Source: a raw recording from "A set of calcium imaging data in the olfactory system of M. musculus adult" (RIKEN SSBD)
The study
Two-photon GCaMP imaging in living mice of sensory neurons, their axon terminals in glomeruli, and mitral/tufted cells, comparing activity during nasal airflow and during odors at several dilutions.

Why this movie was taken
It is one trial of a concentration series (valeraldehyde and benzaldehyde at several dilutions); nobody chose it for what it shows. A tracheotomized mouse expresses GCaMP3 (brighter when calcium rises) in mitral/tufted cells; that these are dendrites in glomeruli is inferred. Odor: valeraldehyde 1:8100 (inferred from the file label). Artificial sniffing, one cycle per 0.6 s (inferred). Both panels show the same 509 x 24 µm strip, 0.66 µm per pixel, enlarged 3x. Top: fluorescence, fixed contrast, lightly smoothed. Bottom: dF/F against the mean of 48-53 s, 4 µm blur: black no change, red +30%, yellow +80%, white +150% or more, blue -25%, cyan -50%. 207 frames, 0.106 s apart, each the mean of 3 scans, covering 48.0-69.8 s of a 73 s recording. Stimulus times were not recorded; an onset near 55 s is inferred from sampled trials of the series, and the offset is unknown. No motion or bleaching correction; detector offset not subtracted.

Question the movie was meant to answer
Does fluorescence along the strip change during the trial, and if so where, when and in which direction?

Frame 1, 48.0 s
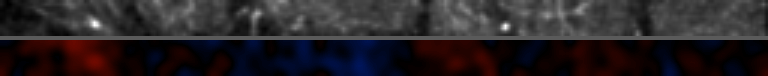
Mitral and tufted cells, the olfactory bulb's output neurons, are resting before the expected odor, with modest and uneven calcium along the strip. Each normally sends an apical dendrite into one glomerulus, where its tuft receives glutamate from sensory axons that share one odorant receptor. Periglomerular and short-axon cells regulate that input, so an odor can excite some glomeruli and suppress others. GCaMP3 reports the calcium that enters tufts through synaptic receptors and voltage-gated channels, and it lags and smooths the spiking.

The grey texture with fine branching processes fits dendritic neuropil, and the narrow dark gaps are probably vessels or borders between glomeruli. The two compact bright spots could be dendrites in cross-section or strongly labelled small structures; their brightness alone does not mean activity.

Relative to the baseline mean, calcium signal is mildly raised near one end, around one bright spot, and in patches past the midpoint, and slightly low in the stretch between. Because this frame belongs to that baseline, these differences probably reflect spontaneous or airflow-driven fluctuation, slight tissue movement or noise. Artificial sniffing continues to move air through the nose, and airflow alone can drive sensory neurons in other preparations. The trial asks whether dilute valeraldehyde shifts particular glomeruli beyond this background.

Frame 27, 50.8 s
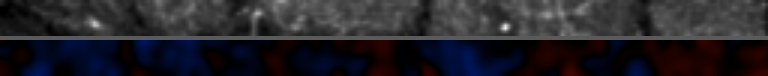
Mitral and tufted dendrites hold no new calcium level, but the resting tissue already follows the artificial sniffing. The signal around the first bright spot rises and falls every 0.6 s, with peaks near 48.5, 49.1, 49.7 and 50.3 s that shrink from about 11% to 3%, and the neuropil beyond the second bright spot swings with it. In other mice, air movement without odor entrains sensory neurons and mitral and tufted cells [PMC7378796], so part of this rhythm could be synaptic. Tissue movement paced by the airflow could look the same, and these two territories alone cannot separate them.

The clearest local transient comes at about 49.8 s, when the rounded patch of neuropil next to that end brightens by about 8% on average and up to 18% in places, nearly to its dark borders, then is back at baseline by 50.3 s. A brief shared input to tufts of one glomerulus would suit that shape, though slight movement or noise could contribute, and one occurrence cannot show what caused it. Any odor response must outlast or exceed such swings.

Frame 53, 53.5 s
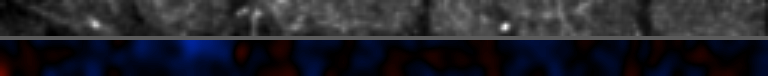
Mitral and tufted dendrites remain at rest, still swinging with the sniff cycle and settling at no new level. The broad neuropil before the midpoint rises at about 51.2 s by only 6% on average, and by up to 12% in places, while tissue around the first bright spot is at its lowest, about 8% down. The two keep alternating about a quarter of a second apart in the 0.6 s cycle, so that rise is probably one beat of a regular rhythm and not a separate burst of input. Airflow-paced movement could brighten one stretch while dimming another; airflow-driven input arriving at different times could also do so.

The rounded patch that flared at 49.8 s shows no comparable burst. It is about 5% low at 53.4-53.5 s, the same size as the swings of its neighbors, so neither inhibition nor a lull in input needs to be invoked. There is no odor response yet, as expected before the inferred onset near 55 s.

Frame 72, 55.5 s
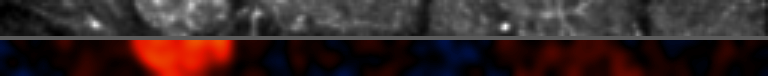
The mitral and tufted dendrites of one glomerulus have just been strongly excited, probably by the start of the odor. The rounded patch that flared at 49.8 s is still close to baseline at 55.2 s, but by 55.5 s its calcium is up by roughly 30-50%. The rise fills the patch and stops at its dark borders while the neighbors stay near baseline, as expected if its tufts share input from one set of sensory axons. Its fine structures brighten in place, which argues against movement. Timing near the inferred onset favors valeraldehyde, but a larger spontaneous or airflow-driven burst remains possible until the signal persists or recurs.

Beyond the second bright spot, neuropil is mildly raised at 53.8, 54.6 and 55.2 s and lower at 54.1 and 54.9 s, partly in step with the region around the first bright spot. Sniff-driven input or slight tissue movement could produce this shared swing, which begins before the response.

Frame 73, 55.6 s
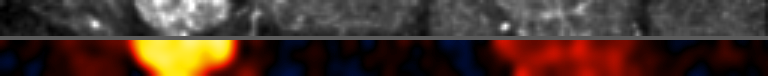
The mitral and tufted dendrites of two glomerular territories are now excited together, one strongly and one weakly. In the rounded glomerulus, calcium nearly triples its rise within 0.1 s to about 80% above baseline, still ending at the dark borders. That is well beyond its 49.8 s burst, which strengthens the case for valeraldehyde. Because GCaMP3 lags, the tufts were probably driven before this peak in brightness, and calcium is still accumulating.

The neuropil beyond the second bright spot climbs to roughly 20%, more than twice its largest earlier swing, with its branching processes staying nearly in place. It stops short of the next dark gap, so a second glomerulus is probably joining. Its later, smaller rise could reflect receptors less sensitive to this odor or stronger local inhibition, or a weak early rise hidden in the background. A coincident airflow burst also remains possible.

The broad neuropil between them stays near baseline, so excitation is selective rather than a strip-wide brightness change.

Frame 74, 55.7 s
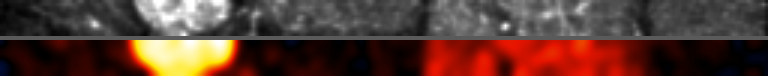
Excitation has spread to mitral and tufted dendrites in another stretch of neuropil, just past the midpoint. Between the dark gap there and the second bright spot, calcium goes from slightly below baseline to roughly 20-30% above it within 0.1 s. The rise begins sharply at that gap, while the broad neuropil on its other side stays near baseline, so a glomerular border fits better than signal spreading through tissue.

The territory beyond the bright spot, already raised, gains a little and now reaches nearly to its far gap. The newcomer could be a third glomerulus, its later start reflecting weaker or slower sensory input or early inhibition. A less raised notch near the bright spot hints at a division, but both stretches could belong to one unevenly driven glomerulus.

The rounded glomerulus still climbs, to about 100%, but by less than in the previous step. Input may be levelling off, though one step cannot show that. Several territories rising together favors odor drive, although a strong shared airflow burst remains possible.

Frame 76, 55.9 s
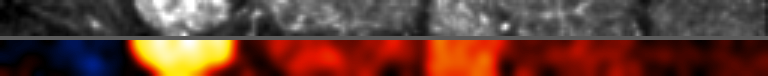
The dilute odor, if this is the odor, is now recruiting glomeruli one after another while the first passes its peak. Mitral and tufted dendrites in the broad neuropil before the midpoint, quiet until 55.7 s, rise to about 10% at 55.8 s and 20% by 55.9 s, over three times their largest swing at rest. That start, about 0.3 s after the rounded glomerulus, probably reflects weaker or slower sensory input, or early inhibition being overcome.

Just past the midpoint gap, tufts climb to about 45% and hold, while those beyond the second bright spot slip from 27% to 15%. These opposite courses, meeting near that spot, make two glomeruli likelier than the single one I left open. The decline could come from periglomerular inhibition or from brief input ending.

Calcium in the rounded glomerulus stays near 104% for one frame and then falls to 93%, as if clearance now exceeds entry. Around the first bright spot it falls slightly below baseline, possibly from lateral inhibition, but no further than earlier swings. The differing start times argue against a strip-wide brightness artifact.

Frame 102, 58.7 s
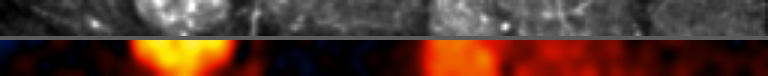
The response has become a train of sniff-paced pulses in two strongly driven glomeruli, each pulse weaker than the first ones. Calcium in the rounded glomerulus peaks at about 90% at 56.4 s, 89% at 56.9 s, 81% at 57.5 s, 67% at 58.2 s and 60% at 58.7 s, falling well below these values between peaks. The glomerulus past the midpoint gap leaves its hold at 56.1 s and pulses in step, at about 104%, 97%, 73%, 68% and 46%. The spacing of about 0.6 s matches the inferred sniff cycle, so each inhalation probably delivers fresh odor before calcium clears. Renewed drive with shrinking peaks fits adaptation: in other mice, successive inhalations often bring less glutamate to these dendrites [PMC8059884]. Growing inhibition is an alternative.

The broad neuropil fades from 21% through 14% and 10% to near baseline, so its recruitment was real but brief. Beyond the second bright spot, tufts also pulse but average about 15%, against at most 2-3% over similar spans at rest, so they carry a weak sustained response. The strong signal stops sharply near that spot, supporting two separate glomeruli.

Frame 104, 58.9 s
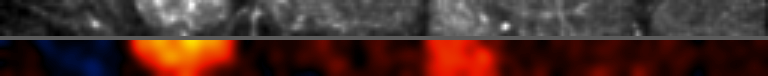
The mitral and tufted dendrites of both driven glomeruli are in the falling half of a sniff cycle, losing calcium together over 0.2 s while staying well above rest. The rounded glomerulus falls from about 60% to 42%, and the one past the midpoint gap from about 46% to 31%, with their borders unchanged. The same decline followed each earlier pulse, so this is probably a lull between inhalations, when less odor reaches the sensory neurons, and not the end of the response.

Tufts beyond the second bright spot drop from about 18% to 6%, reaching their low point slightly ahead of the stronger glomeruli. Part of that swing was already present before the odor, so airflow-paced movement or airflow-driven input probably adds to it. The broad neuropil rises by about 6% while tissue around the first bright spot dips to about 3% below baseline. These two alternated in the same way at rest, which argues against both uniform dimming and odor-evoked inhibition.

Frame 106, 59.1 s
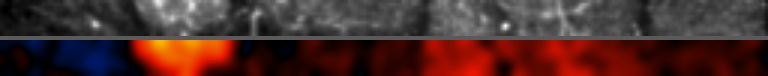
Mitral and tufted dendrites are turning from one sniff cycle into the next, with the weak territory beyond the second bright spot turning first. Its calcium goes from about 6% at 58.9 s to 9% and then 16% by 59.1 s, most strongly around its branching processes. The rounded glomerulus instead falls to about 31% at 59.0 s and has regained only 37%, and the one past the midpoint gap reaches about 20% and is just levelling off. Both troughs lie below those of the previous cycle, as the whole response continues to decline.

An earlier sensory input could set the lead of about 0.1 s, but the weak territory led by the same amount in the small rhythm before odor. Airflow-paced movement in depth, or a fixed difference in when airflow reaches its sensory neurons, therefore explains the order as well as odor does. The two territories have similar calcium on either side of the second bright spot, yet their different turning times still favor separate glomeruli. Tissue around the first bright spot stays slightly low, too weakly to establish inhibition.

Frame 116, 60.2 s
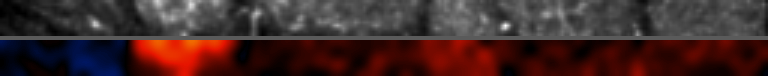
Mitral and tufted dendrites of the two driven glomeruli keep rising and falling together, probably as each artificial sniff delivers more odor to their sensory axons. The rounded glomerulus peaks at about 61% at 59.3 s, falls to 29% by 59.6 s, regains 49% by 60.0 s and drops to 26% by 60.2 s. The one past the midpoint gap follows, with peaks of about 44% and 35% and troughs near 15%. These are the seventh and eighth pulses of the rounded glomerulus since 55.7 s at a mean spacing of 0.6 s, which makes sniff pacing likely even without a recorded sniff signal.

Tufts beyond the second bright spot peak near 59.2 and 59.7 s, about 0.1-0.2 s earlier. The broad neuropil is near baseline when the driven glomeruli peak and about 6% up in their troughs, which argues against uniform brightness changes. It held almost the same opposite timing before the odor, so airflow-paced movement fits better than lateral inhibition. That movement is worth only a few percent elsewhere, so it can add little to the large swings of the driven glomeruli.

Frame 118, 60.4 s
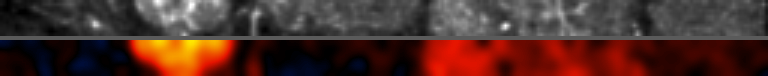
The next sniff is probably re-exciting the mitral and tufted dendrites, starting one more pulse in a train that began at 55.5 s. The rounded glomerulus gains little by 60.3 s, then climbs to about 45% by 60.4 s from 26% at 60.2 s, while the one past the midpoint gap goes from about 15% to 27%. Both start well above baseline, so each pulse seems to add calcium before the last has cleared.

Tufts beyond the second bright spot again lead, going from about 6% to 16% by 60.3 s and then levelling off. Earlier sensory input could explain this repeated order, but their branching processes also sharpen in that first step and the same lead was present before the odor, so sniff-linked tissue movement remains a rival.

The broad neuropil slips from about 6% to 1% above baseline, as in earlier cycles, while tissue around the first bright spot recovers toward baseline. These opposite, weak swings also resemble those at rest, so they are no evidence of lateral inhibition.

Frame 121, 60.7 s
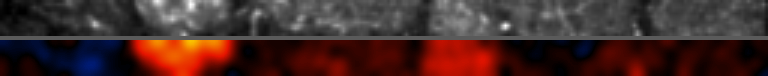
The mitral and tufted dendrites of the two driven glomeruli complete another cycle, probably as one sniff's odor drive peaks and wanes. Calcium in the rounded glomerulus reaches about 52% above baseline at 60.5 s and falls to 34% by 60.7 s. The one past the midpoint gap peaks near 37% at 60.5 s, then slips to about 24%. Peaks near 59.3, 60.0 and now 60.5 s keep close to the inferred 0.6 s cycle. Both peaks are about as high as the last, so drive is being renewed, but far below the 90-100% of 56.4 s, so the tufts respond less to each sniff than they first did.

Tufts beyond the second bright spot are already falling, from about 16% to 3%, while the adjoining glomerulus is still gaining. This repeats their earlier turn and supports separate inputs on either side of the spot, although airflow-paced movement contributes to the weak side.

The broad neuropil again turns weakly positive, to about 8%, as the driven glomeruli decline. Rhythmic movement explains this better than release from lateral inhibition, because the timing is the same as before the odor.

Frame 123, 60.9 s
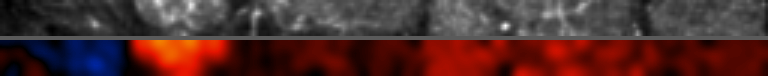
The next cycle seems to be starting in the mitral and tufted dendrites beyond the second bright spot, while the two driven glomeruli are only just leaving their trough. Those tufts stay under 5% until 60.8 s, then reach about 16% by 60.9 s, their fourth upswing since 59.1 s at a spacing near the inferred 0.6 s sniff. The rounded glomerulus dips to about 26% and regains 29%, and the one past the midpoint gap falls from 24% to 16% and regains 20%, so the weak territory leads again.

Its branching processes sharpen with the rise and a rhythm of similar timing preceded the odor, so sniff-linked movement in depth may account for much of the swing. Its raised average since 55.6 s is better evidence of odor drive than its individual peaks.

The broad neuropil peaks at about 10% at 60.8 s, opposite the driven glomeruli and somewhat above its swings at rest, while tissue around the first bright spot is about 7% low. Movement or a small renewed input could add to the first; neither establishes inhibition.

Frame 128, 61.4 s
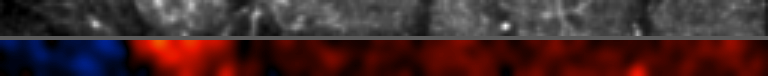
The mitral and tufted dendrites of the two driven glomeruli pass through one more cycle of calcium entry and clearance, probably another sniff of odor. Calcium in the rounded glomerulus peaks near 45% at 61.1 s and falls to about 21% by 61.4 s; the one past the midpoint gap peaks near 30% and drops to about 12%. Ten peaks in the rounded glomerulus since 55.7 s average 0.6 s apart, strengthening the case for sniff pacing. Both glomeruli are losing height, but unequally: since 56.4 s the rounded one has fallen from 90% to half that, and its partner from about 104% to less than a third. Adaptation of their sensory axons or inhibition could differ between them.

Tufts beyond the second bright spot again turn first, peaking near 18% at 61.0 s, fading to 3% by 61.3 s and edging up by 61.4 s.

Tissue around the first bright spot is closest to baseline when the driven glomeruli peak and dips as they decline. Prompt lateral inhibition would predict the reverse, and a similar swing preceded the odor, so rhythmic movement fits better.

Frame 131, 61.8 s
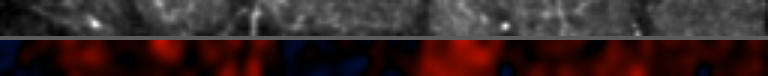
The mitral and tufted dendrites of the two driven glomeruli part ways: the rounded glomerulus misses its next upswing while the one past the midpoint gap makes a small one. A shared peak was due near 61.7 s. Instead, calcium in the rounded glomerulus keeps falling, from about 21% to 6%, with a small patch still higher and much of it at baseline. This is its lowest level since the response began. A steady decline with no new pulse suits clearance of calcium without fresh entry, so its drive has probably stopped or been inhibited. The odor may have ended, but one missed cycle cannot show that.

The other glomerulus rises from about 12% to 20% at 61.6-61.7 s and is back to 15% by 61.8 s, two-thirds the height of its last pulse, perhaps driven by residual odor or airflow alone. Tufts beyond the second bright spot also make a smaller upswing, to about 12% at 61.5 s. Tissue around the first bright spot turns weakly positive and the broad neuropil returns to baseline, much as in earlier cycles, so sniff-linked movement continues and may contribute to these small rises.

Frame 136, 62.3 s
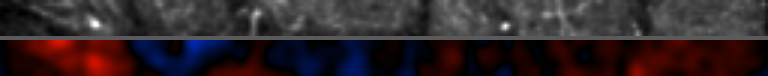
The odor-driven excitation has ended in both glomeruli, probably because the odor stopped reaching the sensory axons. The mitral and tufted dendrites just past the midpoint gap lose calcium from about 15% above baseline to 3% by 62.1 s, and no new upswing appears by 62.3 s, when the next sniff-paced peak was due. The small rise that peaked near 61.7 s was therefore probably the last one, whether from residual odor or airflow. Receptor adaptation could end the drive too, but two glomeruli stopping within one sniff favors odor offset, and strong responses in other trials of this series, with either odor, also fall steeply at 61-62 s.

The rounded glomerulus reaches baseline by 62.0 s and is about 4% below it by 62.3 s, still within its earlier swings. Tissue around the first bright spot rises to about 14%, as release from lateral inhibition might produce, but the spot itself sharpens then and the rise falls on the sniff rhythm, so movement in depth may explain it. Tufts beyond the far dark gap, mildly raised by about 6% since 55.9 s, reach 11% at 62.1 s, too weak to call an off response.

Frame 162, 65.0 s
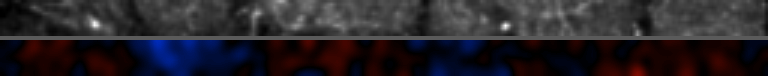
The mitral and tufted dendrites of the glomerulus that responded for longest at high level now sit below their resting calcium, probably because the odor left them suppressed. The rounded glomerulus settles about 8% low by 62.5 s and stays 6-10% low in every frame to 65.0 s, largely within its dark borders, so this outlasts the brief dips seen before the odor. The loss is deepest where its response had been largest, and its 0.6 s rhythm, weak but clear at rest, has shrunk to less than half. Lingering inhibition, or adapted sensory axons supplying less airflow-driven input, could do both. Bleaching alone fits poorly, because neighbors do not fall as far. The glomerulus past the midpoint gap is mildly low near 64.1 s, by up to 7%, and neither shows a renewed response.

Tissue around the first bright spot pulses every 0.6 s to about 7-16% and returns near baseline between pulses. The spot and its processes sharpen with each rise, so movement now explains the 62.3 s rise better than release from inhibition. Tufts beyond the far gap remain raised by up to 9%, fading after about 63.5 s.

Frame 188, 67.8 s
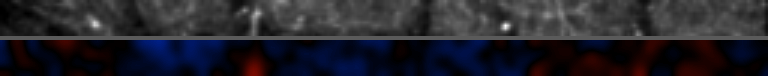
The mitral and tufted dendrites of the rounded glomerulus stay suppressed, about 6 s after their response ended. Their calcium averages about 8% below rest throughout, dipping to 11% low at 66.0-66.2 s and standing 6% low at 67.8 s; swings of that size are ordinary here, so there is no sign of recovery. Persistent inhibition, or sensory axons that have not recovered from adaptation, could hold the level steady.

The glomerulus past the midpoint gap rises to about 7% above baseline at 66.0 s and is weakly low again near 67.5 s, so its mild dip near 64.1 s was probably fluctuation rather than suppression. Lasting suppression is thus confined to the rounded glomerulus.

Tissue around the first bright spot keeps pulsing with the sniff cycle, up to 17% at 65.3 s, and the pulses shrink to about 4% by 67.6 s. The neuropil beyond the second spot pulses by up to 9% with it, its branching processes sharpening. A similar rhythm preceded the odor in both. Movement in depth probably explains them, and no odor-like response returns.

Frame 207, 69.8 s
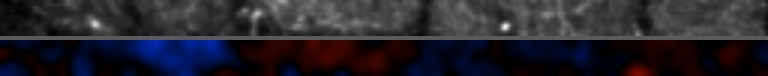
The mitral and tufted dendrites of the rounded glomerulus are still suppressed at the end of this record, about 8 s after their response ended. Their calcium stays about 9% below rest, ranging from 7% to 11% low, so nothing in this stretch shows recovery. A fall below rest implies that these tufts had ongoing calcium entry to lose, as their weak sniff-paced rhythm before the odor suggests. Adapted sensory axons that pass on less airflow-driven input, or persistent inhibition, could remove it. In other mice, suppressed calcium in these dendrites nearly always came with reduced glutamate input during odor responses [PMC8059884], which leans toward the axons. Slow focal drift remains possible, although neighbors show no comparable loss.

The glomerulus past the midpoint gap stays only about 2% low, so lasting suppression is seen in the rounded glomerulus alone. Tissue around the first bright spot and beyond the second rises together to about 8% at 69.4-69.5 s, then returns near baseline, while the broad neuropil swings weakly the opposite way. Movement paced by the sniff probably explains that better than renewed excitation.

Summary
Mitral and tufted cells receive input from sensory axons in glomeruli, shaped by local inhibition, and carry the result out of the olfactory bulb. GCaMP3 here reports calcium entering what are probably their dendritic tufts. From 48 to 55.4 s the tufts rested, with small 0.6 s swings that match the sniff cycle and a brief burst in the rounded glomerulus at 49.8 s. That glomerulus was excited from 55.5 s and averaged about 104% above baseline by 55.7 s. Tufts just past the midpoint gap joined at 55.7 s and also reached about 104%, at 56.4 s. Both then pulsed every 0.6 s, probably with each sniff, on a falling level: by 61.1 s peaks were about 45% and 30%. The rounded glomerulus lost its drive after that pulse, its partner one pulse later. The rounded one then stayed about 8% below rest to 69.8 s. Weaker responses appeared in the broad neuropil (21%, fading within about 2 s) and beyond the second bright spot (about 14% on average for 6 s).

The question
Yes: fluorescence changes clearly, though the movie only partly shows that odor caused it. Two territories brighten strongly and stay raised for about 6 s, the rounded glomerulus first (55.5 s) and the stretch past the midpoint gap next (55.7 s). Frames at 55.7, 60.2 and 61.4 s show the rise and its decline, and the 69.8 s frame shows the later decrease, confined mainly to the rounded glomerulus. Sharp borders and unequal timing argue against global brightness change or movement. The onset fits the inferred odor time, and other trials of the series start within about 0.5 s of it and have strong responses falling at 61-62 s, but stimulus and sniff times are unrecorded. The weak territories exceed their resting levels, but their 0.6 s swings resemble those before odor and are probably partly tissue movement. The percentages are averages over each territory and depend on an unsubtracted detector offset.

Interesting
1. Suppression outlasts excitation in the rounded glomerulus alone, for about 8 s, and the weak 0.6 s rhythm it had at rest shrinks to less than half, while neighboring tissue keeps its own. Adapted sensory axons passing on less airflow-driven input would explain both; so might persistent inhibition. I am fairly sure of the dip, unsure of its cause: a stronger response of this glomerulus to benzaldehyde 1:8100 left almost no early dip. Imaging axons and tufts together, with and without nasal airflow, would help; a structural marker would exclude drift.

2. The rounded glomerulus starts about 0.2 s before its partner and loses its drive one cycle earlier. The same start order appears in the four other trials checked, with either odor, so it is probably a property of these glomeruli or their airflow timing. Recorded sniffs would test it.

3. The two glomeruli adapt unequally: from 56.4 to 61.1 s peaks halve in the rounded one but fall by about 70% in its partner. At 1:100 and 1:300 both responses lose most of their size by about 59 s, while the broad neuropil, barely recruited here, responds strongly. In other mice, raising concentration often turned steady inhalation-paced glutamate input into adapting input [PMC8059884]. I am fairly confident of the decline, unsure of its source. Varying sniff rate and locally blocking inhibition would help.

